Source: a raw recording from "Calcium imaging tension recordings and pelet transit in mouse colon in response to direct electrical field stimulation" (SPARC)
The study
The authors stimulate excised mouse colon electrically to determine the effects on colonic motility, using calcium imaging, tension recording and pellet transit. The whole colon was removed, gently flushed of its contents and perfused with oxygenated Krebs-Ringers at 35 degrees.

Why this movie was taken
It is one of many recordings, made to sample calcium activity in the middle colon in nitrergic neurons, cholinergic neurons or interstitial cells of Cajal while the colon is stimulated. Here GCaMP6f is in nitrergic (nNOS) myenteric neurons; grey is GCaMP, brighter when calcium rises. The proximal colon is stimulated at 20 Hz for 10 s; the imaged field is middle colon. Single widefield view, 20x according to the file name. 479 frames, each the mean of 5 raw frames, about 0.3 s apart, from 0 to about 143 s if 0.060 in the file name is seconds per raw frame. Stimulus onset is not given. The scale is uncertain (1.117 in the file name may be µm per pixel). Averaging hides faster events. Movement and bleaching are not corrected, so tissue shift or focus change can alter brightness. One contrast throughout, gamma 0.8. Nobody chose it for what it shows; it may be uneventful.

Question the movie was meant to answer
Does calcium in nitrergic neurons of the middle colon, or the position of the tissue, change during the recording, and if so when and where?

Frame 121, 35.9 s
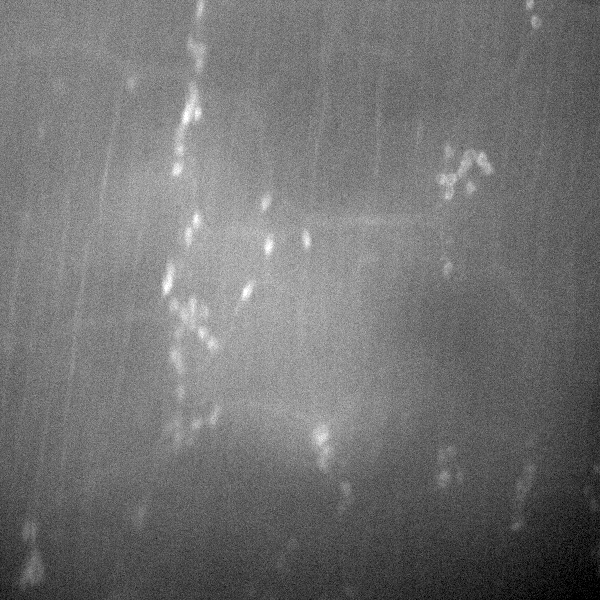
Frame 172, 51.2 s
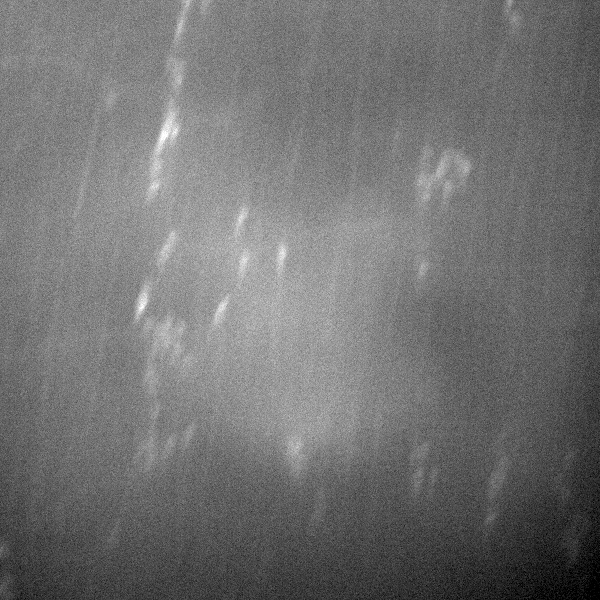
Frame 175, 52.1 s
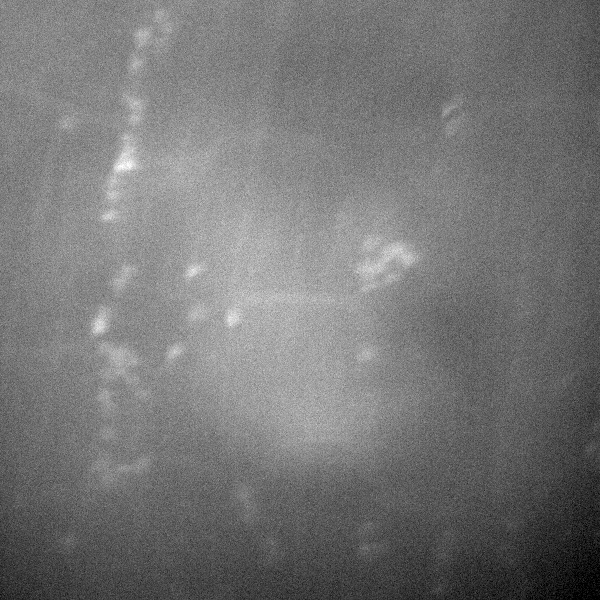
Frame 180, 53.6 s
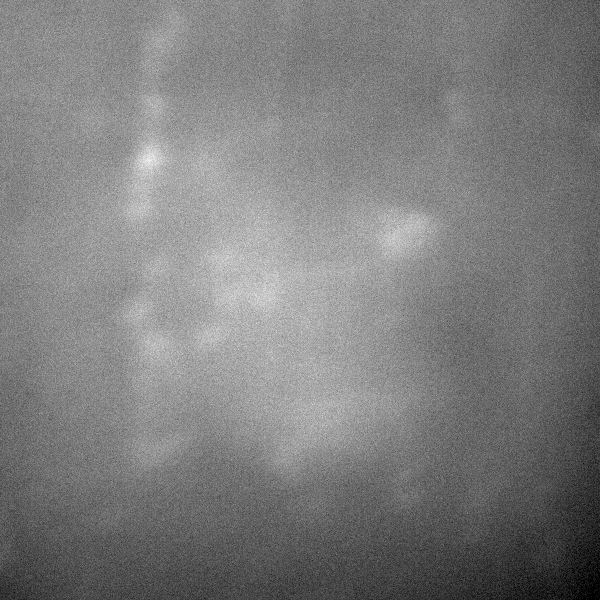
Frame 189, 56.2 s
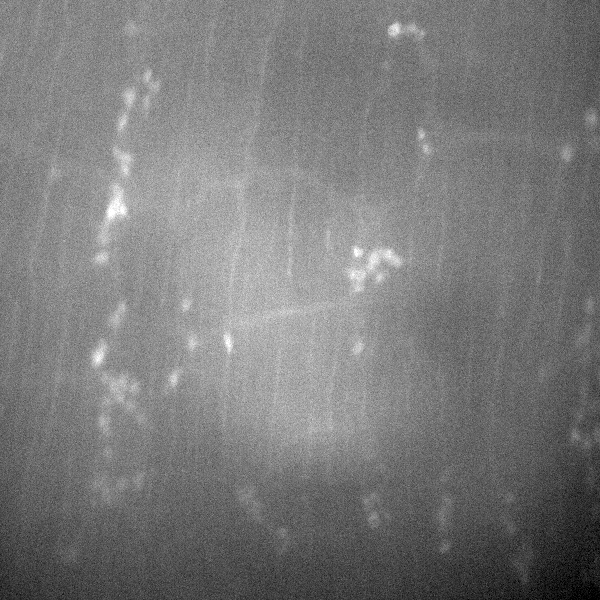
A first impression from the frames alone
Several neurons that are bright at rest do not join the collective response and may dim during it. Seen: between 36.5 and 40.7 s the solitary cell nearest the far ganglion, the oblique spindle cell near the cluster and the elongated pair on the chain look unchanged or dimmer. Close neighbours (the middle solitary cell, the chain pair and one cluster cell) become intense, and the bundles are sharp. Inference: these could be a functionally different nitrergic subset, silent or inhibited during descending drive, with high resting calcium or high expression. The nuisance explanation is that they lie at another depth and leave focus as the plexus sharpens.

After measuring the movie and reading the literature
A few gut neurons dim while most brighten
When the upper mouse colon is stimulated electrically, most nitric-oxide neurons further down light up, but a few (1 of 38 tracked sites in this movie, 9 of 131 in a second) grow dimmer instead, seconds before the gut wall moves, and later recover.

What is missing comes first: the cause cannot be tested here. There is no calcium-insensitive dye, drug, repeat stimulus or cell staining, and the stimulus onset is inferred from the collective response.

The first reader thought that bright-at-rest nitrergic neurons sat out the collective response and perhaps dimmed. Of its four named cells, one truly dims. The elongated pair responds (upper cell clearly, lower briefly) but is already falling in the still at 40.7 s. The oblique spindle does not rise; one measure shows a dip and another does not.

The solitary cell nearest the far ganglion falls from an amplitude of 107 to 77, stays at 86-89 until about frame 155, and recovers. Its peak brightness also falls this low in later unstimulated frames, but there the cell is visibly wider and its integrated volume is kept. During the stimulus the volume itself falls, while width is normal at 138-155. None of 26 rest and 16 later matched frames is as low. In the first three seconds some blur or stretch cannot be excluded. A strict survey finds it as the only dimmer among 38 sites, with no false hits in eight sham windows.

A second nitrergic movie with a nearly still wall repeats it: 11 of 131 sites dim, 9 without a rise, against 0-3 in sham windows. They drop to about 0.7 of rest among rising neighbours and recover to 0.97 (images). There the fall builds over several seconds and continues past the presumed end of stimulation towards the contraction at about frame 168, and unresponsive control cells slip by 9% too. The third nitrergic movie moves too much to judge, and a cholinergic movie shows no excess but also moves. So the claim covers two movies from two animals, one trial each.

Could processing make this? Averaging five raw frames can hide a short burst before the fall, so undershoot stays possible. It cannot by itself create a sustained drop beside rising cells. Gamma was reversed, and clipped cells were excluded in the second movie. Widefield projection mixes depths, which is why raw brightness had to fall as well. Only one stimulus excerpt exists per movie, so reproducibility within a cell is unknown.

The likeliest account is loss of tonic calcium activity in a minority of nitrergic neurons as the gut moves towards contraction. The apparent source paper, PMC11937701, already describes nitrergic 'off' cells that fall silent just before contraction, and a minority unresponsive to proximal stimulation. What remains new is modest: the fall can already be seen while proximal stimulation is exciting neighbours. Whether that is inhibition, lost excitation, undershoot or a non-calcium effect is open. Hexamethonium or GABA blockers, unaveraged frames and repeat stimuli would decide.

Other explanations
1. Focus or depth change: about 10-15%. For: slight widening at 127-137 in the main movie; widths in 20_0610 rise 2-11% in the dimmers (this second-moment width also grows as signal falls), and control cells slip 9%. Against: main-movie width is not increased at 138-155 while volume is lowest; matched frames are never as low; responding neighbours stay sharp.
2. Soma stretch by wall relaxation: about 10%; may add to the first seconds in the main movie.
3. Rising neuropil subtracted as background: rejected for the final counts, which also require raw brightness to fall. It did inflate the earlier 20 of 134 (e.g. 421,355).
4. Bleaching: rejected, since signal recovers.
5. Clipping: rejected for the far solitary cell (3 clipped px at rest, 0 during); unresolved for the oblique cell; excluded in a check.
6. Undershoot after a brief burst: about 30%. Seen in 2 of 11 dimmers in 20_0610 and in some main-movie cells; a burst too small to pass the threshold may precede others.
7. pH or other non-calcium effect on GCaMP: about 10%, untested.
8. Direct current spread: unlikely, untested.
Rivals can act together, so figures overlap.

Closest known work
PMC11937701 (opened, passages) is nearest. Same: preparation, stimulus, nitrergic neurons that shut off just before and during contraction, and a minority unresponsive to proximal stimulation. Left as new: a lowered somatic signal in a few cells (1 of 38; 9 of 131) while proximal stimulation excites their neighbours, about 5-10 s before wall movement.
PMC4639702 (opened, passages): a proportion of nNOS-GCaMP3 neurons reduce transients in spontaneous CMMCs; no such electrical stimulus.
PMC5816811 (abstract only): GABA modulates train-evoked calcium in mouse ileal myenteric neurons; possible mechanism only.
Searches 5, 9, 18, 24, 29, 30 found nothing closer.

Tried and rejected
Global registration call failed on a library argument; replaced by FFT shifts plus local tracking. Early 20_0610 counts (31 no-rise dimmers; 20 of 134) are withdrawn as inflated by neuropil. A check, without registration, gave 13 of 155 sites but one sham window (71-84) gave 30; this was a 3-5 px sideways shift missed by tracking, since with registration the same window gives 3 or fewer and none of the final 11 dims there. The rise criterion is imperfect: sham 'rises' were up to 21 of 155. 'Bright cells do not respond' as a rule is rejected. Dimmers in 20_0923 rejected (sham equal).

